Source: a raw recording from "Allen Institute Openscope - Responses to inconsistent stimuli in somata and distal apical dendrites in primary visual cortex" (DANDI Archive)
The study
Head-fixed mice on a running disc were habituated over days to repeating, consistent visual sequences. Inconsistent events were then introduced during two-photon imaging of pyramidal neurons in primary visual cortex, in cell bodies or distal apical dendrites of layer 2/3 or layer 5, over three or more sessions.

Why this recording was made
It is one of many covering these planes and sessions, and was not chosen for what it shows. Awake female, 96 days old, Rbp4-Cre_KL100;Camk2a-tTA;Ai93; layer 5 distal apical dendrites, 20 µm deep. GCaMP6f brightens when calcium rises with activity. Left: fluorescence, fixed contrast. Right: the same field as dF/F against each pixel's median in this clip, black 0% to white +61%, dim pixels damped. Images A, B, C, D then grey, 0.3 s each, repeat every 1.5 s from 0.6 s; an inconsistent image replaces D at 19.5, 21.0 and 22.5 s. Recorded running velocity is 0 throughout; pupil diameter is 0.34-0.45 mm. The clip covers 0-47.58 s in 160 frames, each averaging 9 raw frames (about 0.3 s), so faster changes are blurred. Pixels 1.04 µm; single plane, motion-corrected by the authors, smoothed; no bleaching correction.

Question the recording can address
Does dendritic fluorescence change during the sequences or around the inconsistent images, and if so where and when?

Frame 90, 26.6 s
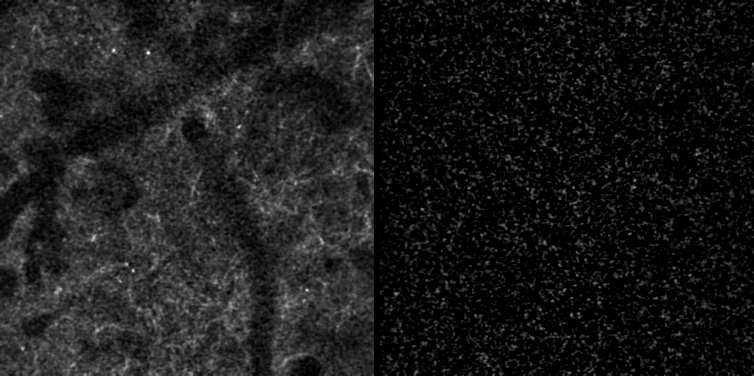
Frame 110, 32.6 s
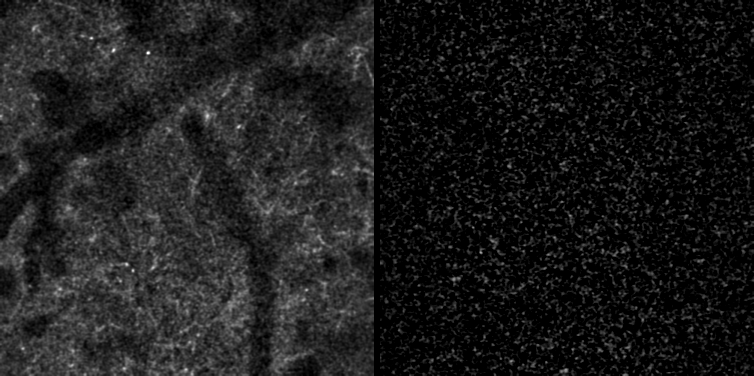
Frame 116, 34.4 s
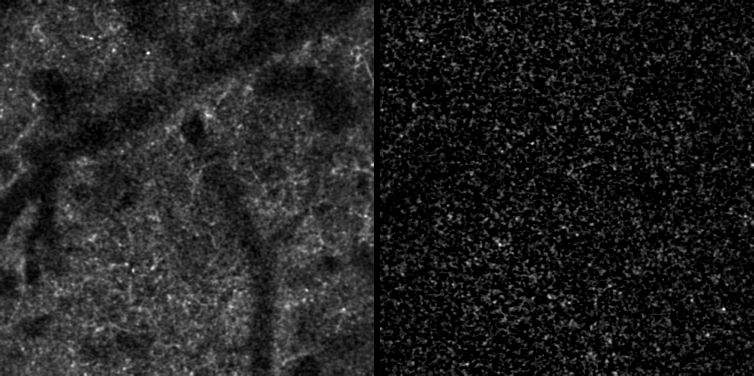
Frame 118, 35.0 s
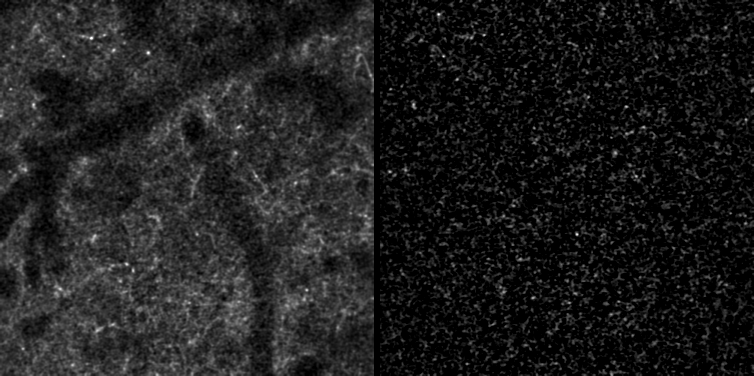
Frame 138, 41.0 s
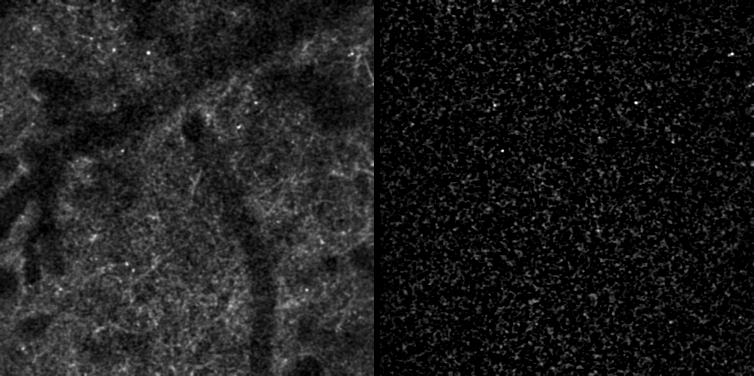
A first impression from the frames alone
After the inconsistent images, separate dendrite groups fire almost only between expected D and the end of grey. The summary tests each branch group alone and finds no fixed phase. Pooling the noted events gives a different picture. The clear events after 25 s peak at about 25.7, 27.5, 28.7, 33.2, 34.7, 42.2, 45.2 and 47.0 s. With sequences starting at 0.6 s and repeating every 1.5 s, six fall about 1.1 s into the sequence (late D into grey) and two at about 1.4 s (late grey). None falls in A, B or C. Events before 25 s are more mixed: about 5.7, 12.6, 12.9, 20.6 and 23.6 s lie in A to C, while 12.0, 13.8, 18.0, 18.3 and 20.0 s lie from D onward. Each tuft may fire rarely, but in a shared window that matches the field-wide high from D into grey. That could be a delayed response to late images, an offset response, or a window of higher tuft excitability that sharpened after the inconsistent images. The pooling is post hoc, uses few events, and relies on notes rather than blind detection, so this is a hypothesis.

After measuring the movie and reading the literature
Late-sequence dendrite flashes: real timing, unproven change
After one set of odd images, 10 of 12 moments with clear dendrite flashes fell around the end of the fourth image and the following grey, but this rests on perhaps six separate places in one clip, and none of three other image-sequence recordings showed it.

The tests that matter most could not be run, or went against the claim. The full session at 30 Hz, with true cell identity, was not available. Counting each place once leaves 5 of 6 in the late window, no longer significant (R p=0.07, corrected 0.16). None of three other Gabor clips repeats the pattern.

What is seen: layer 5 tufts here fire rarely, lighting a branch or branch group for one or two 0.3 s frames. The first reader noticed that after the inconsistent images these flashes come late in the A-B-C-D-grey cycle. All 8 named flashes are real, and the detector is clean, with 158 rises and no falls. After 24 s, 10 of 12 clear event frames, and 7 of 7 larger ones, lie in the two slots covering late D and grey, against 6 of 17 and 6 of 15 before (Fisher p about 0.02; corrected clustering p about 0.006). The pattern fades when all detected events are counted (11 of 20 versus 10 of 28, p=0.24), and weakens to 9 of 12 (corrected p=0.052) if each group is dated by its first faint branch.

What is not shown is a change caused by the inconsistent images. Field-wide fluorescence follows the same cycle before and after, lowest in the frame starting near C and highest in the frame starting near D. The flashes mostly start one frame later, so they do not match that peak. In rec_15962872 a D-to-grey lean precedes the inconsistent images. Branches lack a fixed phase: the lower-edge tuft fired at 0.59, 1.45 and 0.54 s.

Cause is untested. A frame starting at 1.1 s holds the end of D and the start of grey, 0.2 to 0.5 s after D began, where visual delay and calcium kinetics (established knowledge) would place a response to D. The dataset's analysis paper, PMC10860604, reports responses to D or its replacement persisting into grey. My preferred reading (about 60%) is therefore a sparse late-sequence visual response seen through few events. Evidence against it is that events before the inconsistent images are not significantly locked (p=0.16), nor are those in two of three other Gabor clips. Pure chance stays near 25%; real sharpening about 7%.

Averaging nine frames leaves five time slots per cycle and blurs D into grey; it would not favour one slot, but the 48 s excerpt with one transition could produce an apparent change. The claim covers this clip only. What would be new, timing that narrows after violations, remains a hypothesis for the full session.

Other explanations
1. Chance grouping without real locking in these events, about 25%. For: post hoc finding; corrected p about 0.05 to 0.07 with earliest onsets; 5 of 6 places, corrected p=0.16; 0 of 3 replicates; flow control nominal p=0.02. Against: corrected p=0.005 to 0.006 with main-branch onsets or peaks.

2. Genuine sharpening after inconsistent images (excitability or expectation window), about 7%. For: 10/12 vs 6/17, Fisher 0.022. Against: one transition, 0 of 3 replicates, all-size events p=0.24, field profile similar.

3. Different cells active in the two halves, each with its own image or orientation preference, about 7% as the main cause, more as a contributor. For: the lower-edge tuft at frames 20, 68, 80 (0.59, 1.45, 0.54 s) dominates early, others later; footprints of 93 and 112 were active earlier in the clip at 0.55 to 0.87 s. That also shows branches have no fixed phase. Orientations are not available.

4. Motion, display or detector artefact, about 1%. Branch shapes with decay, 0 falls, shifts <=0.2 px.

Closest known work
Nearest: PMC10860604 (opened, passages), same dataset: responses to D/U persist into G; D-U differences change within sessions. What is left as new is only the timing of separate large branch events in consistent sequences after a violation, and that is not established here.
PMC10192216 (opened, passages): dataset descriptor, sequence traces.
PMC6974354 (opened, passages): V1 L5 tufts have widespread correlated transients, increased by visual stimulation; fits branch groups lighting together; no sequences.
PMC10849505 (opened, passages): L2/3 of V1, ABCD then grey, temporally specific activity in grey; not L5 tufts.
PMC12803279 (not opened; search opening only): V1 global/local oddball sequences.

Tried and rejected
Motion, saturation, repeated frames: rejected as causes. Projection: single plane, so none; tufts at the field edge are cut, so one cell can look like several. Averaging: 9 raw frames make 0.299 s bins, close to one fifth of the 1.5 s cycle, so only five phase slots exist and they drift just 0.12 s over the clip. This cannot itself favour one slot, but it blurs D into grey and makes small counts look tidy. Excerpting: 48 s of about 70 min, with one transition, could well have produced an apparent before/after change. The median baseline and fixed threshold favour large events, where the effect is strongest.

Rigid shifts of the train are uninformative with five slots; random frame placement was used and ignores dependence between events. Place-merging is crude and low-powered (6 places). True cell identity, 30 Hz onsets, full session and other mice's violation blocks could not be tested. rec_15962803 is dominated by arousal and rec_15962872 has six event frames afterwards, so the failures to repeat are not strong.

